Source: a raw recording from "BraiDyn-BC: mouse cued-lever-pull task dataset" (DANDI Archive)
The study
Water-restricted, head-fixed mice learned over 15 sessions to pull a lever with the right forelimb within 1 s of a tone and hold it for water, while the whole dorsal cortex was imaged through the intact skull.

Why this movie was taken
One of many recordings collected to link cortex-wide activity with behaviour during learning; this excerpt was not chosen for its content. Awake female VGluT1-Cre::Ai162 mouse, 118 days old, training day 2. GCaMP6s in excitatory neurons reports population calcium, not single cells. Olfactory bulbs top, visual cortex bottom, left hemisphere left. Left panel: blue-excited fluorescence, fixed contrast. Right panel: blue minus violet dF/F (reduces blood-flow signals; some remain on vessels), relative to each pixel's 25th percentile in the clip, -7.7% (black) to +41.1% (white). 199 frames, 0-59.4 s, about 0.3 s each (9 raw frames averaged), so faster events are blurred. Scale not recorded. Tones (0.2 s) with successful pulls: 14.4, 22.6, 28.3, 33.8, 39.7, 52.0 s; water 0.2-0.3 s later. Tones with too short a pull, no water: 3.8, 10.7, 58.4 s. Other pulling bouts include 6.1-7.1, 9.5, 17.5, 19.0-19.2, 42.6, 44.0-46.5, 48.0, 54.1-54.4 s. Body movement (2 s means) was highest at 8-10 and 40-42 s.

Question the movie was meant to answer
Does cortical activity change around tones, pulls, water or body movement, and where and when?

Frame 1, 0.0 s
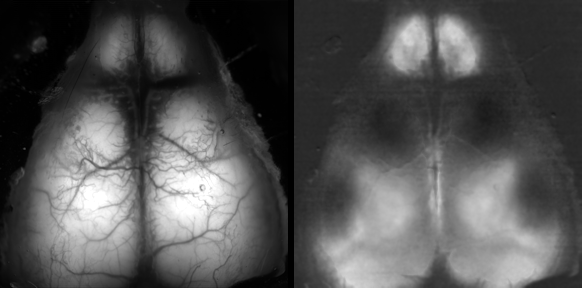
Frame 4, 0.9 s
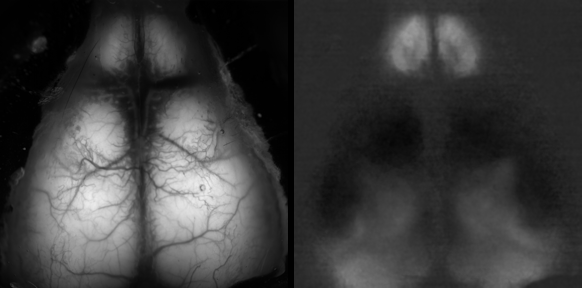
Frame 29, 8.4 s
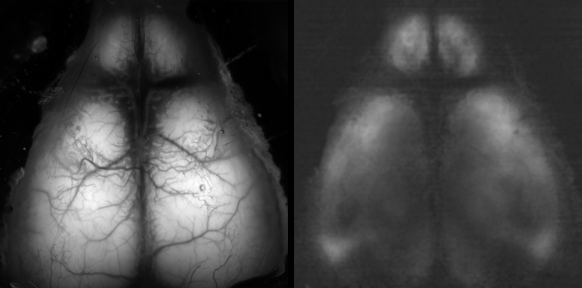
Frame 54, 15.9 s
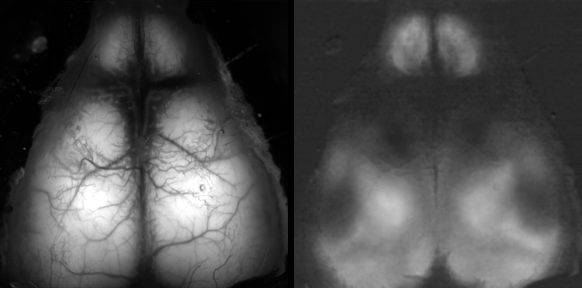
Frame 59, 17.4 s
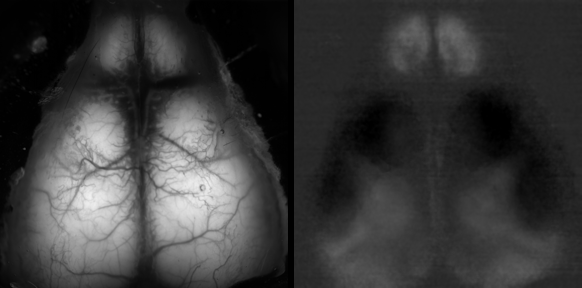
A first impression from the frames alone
Cortical states may follow one another in a directed loop that also runs outside rewarded trials. Seen: a similar order recurs: frontal-lateral activity, broad activation, parietal-posterior activity with frontal silence, deep trough, then frontal-lateral activity again. It occurs across rewarded trials (21.9, 23.1, 23.7, 25.2, 27.0 s; 39.0, 39.9, 42.3, 43.5 s). Parts of it run without reward, from 0.0 s (parietal-posterior) through 1.5 s (trough) to 3.3 s (frontal-lateral), and from 45.6 to 47.4 s. I see no clear full run in reverse, although 44.1-45.6 s re-enters the parietal state directly. Inference: the task may entrain or reset an intrinsic slow arousal-movement cycle, so the front-to-back handover would be one arc of a loop. The notes describe a handover and two states but do not test directionality.

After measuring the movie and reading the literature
Cortical activity circles one way around lever pulls
In five of five one-minute task recordings, activity tended to pass from frontal to parietal cortex in the same direction, and much of this one-way circling could be predicted from lever pulls and body movement, so these clips do not show a cycle that the brain runs by itself.

The first reader saw cortical activity pass through one order repeatedly: front and sides, whole cortex, parietal and rear, low, then front and sides. That is correct. At the quoted frames the regional signals follow this order. Two spatial patterns hold 92% of the variance, and the path through them turns about nine times in one direction in a minute, beyond surrogates. It turns this way in 16 of 17 intervals between pulls. Backward steps exist, 14 against 45 forward, so it is a bias.

Whether the loop is intrinsic cannot be settled here: that needs long rest, whole sessions and face, paw and pupil video. The one resting clip speaks for neither side. Its rotation is not significant (p 0.09) and completes less than one net turn, and lever and load data do not predict it.

In the task clips, behaviour accounts for much of the loop. 'Without reward' is not 'without movement': four of four quoted examples fall in, or under a second before, a pull, and seven of seven large parietal peaks sit at pulls. Predicted on held-out time, pulls and body movement give 43 of 69.8 units of rotation, against a median of 13 when shifted in time; three other task movies agree and a fourth is marginal (p 0.059). The rules add a rhythm, since each pull restarts a 3-4 s wait. Two regions answering one movement with different lags trace a one-way loop without a clock. This is inferred; regression cannot say whether movement drives the loop or the reverse.

Something is left: about 30% of the rotation here, p 0.08 in-sample and 0.028 held out, with low values also in day 7 of this mouse and at rest. Pull-free stretches rotate in two task movies but not in three. Unseen whisking or arousal could explain this. All five other movies share the sign, but one is significant alone, and day 14 makes under one net turn. Frame averaging and baseline choice should not create direction. The blue-only panel shows it too, with a shorter lag.

The source describes pull-aligned maps with fast MOs recovery and pupil-like posterior areas, not direction. A 2026 preprint, readable only as an abstract, claims rotational dynamics in mouse cortex at rest whose phase predicts cued pulling. An eLife lever-pull study warns that repeated pulls likely enforce such oscillations. What is new is the regional order and the behavioural share in five clips: a modest addition.

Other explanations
1. Intrinsic slow cycle entrained or reset by the task (first reader), about 15-20%. FOR: residual rotation in main, day 7 and rest; pull-free stretches in main and other2; behaviour does not explain the rest clip. AGAINST: most task rotation is predicted from behaviour; pull-free direction is lost in 3 of 5 task movies; rest is not significant, with 0.9 net turns in one minute; 4 of 4 quoted 'free' examples touch pulls.

2. Unmeasured movement or arousal (whisking, posture, pupil) produces the residual. Compatible with every result here and not separable from rival 1.

3. The reverse causal order: an internal loop triggers the pulls. Not separable by regression; the regressors include times before the pull, but causal-only ones give similar results (44.6 of 69.8).

4. Blood flow or correction, about 5-10%. Rotation is present in the uncorrected blue panel, so subtraction did not create it, but that panel contains blood flow too and the lag differs (0.3 against 1.2 s). Patterns are bilateral and areal.

5. Projection, averaging, excerpting. Averaging 9 raw frames and a per-pixel 25th-percentile baseline act equally forward and backward in time and should not create direction (established theory). Indicator decay common to all areas cannot create a lag; unequal decay could add one. Choice of components is met by fixed regions. Excerpting matters: 60 s of a 30 min session.

6. Chance: rejected for main; not rejected alone for 4 of the other 5 movies.

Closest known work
PMC13738511 (bioRxiv) and PMC13746218 (arXiv), 'Spontaneous brain-wide rotational dynamics constrain cue-evoked behavior', Oct 2026. Both opened; only the abstract is available. SAME: rotational, irreversible dynamics in mouse cortex-wide calcium imaging, a mode found at rest whose phase at a randomly timed cue predicts a lever pull. UNKNOWN: dataset, areas, direction, period. The task resembles this dataset but I could not verify that it is the same.

PMC9671502 (eLife 2022), passages of the full text read. SAME: wide-field imaging, water-rewarded lever pulls, slow oscillations, pulls biased to a phase, motor cortex inhibited from about 5 s before; states that oscillations are likely enforced by repetitive, stereotyped recent pulls. DIFFERENT: self-initiated task; no frontal-to-parietal loop in the passages read.

PMC10120783 (preprint), passages read: area changes before, during and after locomotion; no loop. PMC10861525: abstract in search only; travelling waves explain rotational dynamics in motor areas.

LEFT AS NEW: the frontal-to-parietal order of the loop in these clips, and the count that behaviour predicts 45-80% of it held out in five task clips (other4 marginal). This is small.

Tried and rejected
Own PC2 was rejected as the main test across animals because maps differ; its PC1-PC2 rotation was significant in 4 of 6 movies, absent in other3 and rest. Fixed frontal and parietal regions were used instead. PC1-PC3 and PC2-PC3 gave mixed signs. The regions sit at the same pixel positions in all mice, without atlas registration. Pull-free stretches were not used as proof of an intrinsic loop (9 steps in main at more than 3 s after a pull). In-sample regression (17% left in main, 14-32% in other task movies, 72% at rest) overfits with many regressors, so held-out prediction with time-shifted controls replaced it; the share left in main rose to 30%. The onset-only model ignored bout length and load. Searches for irreversibility or quasi-periodic patterns in mouse wide-field imaging gave nothing closer.

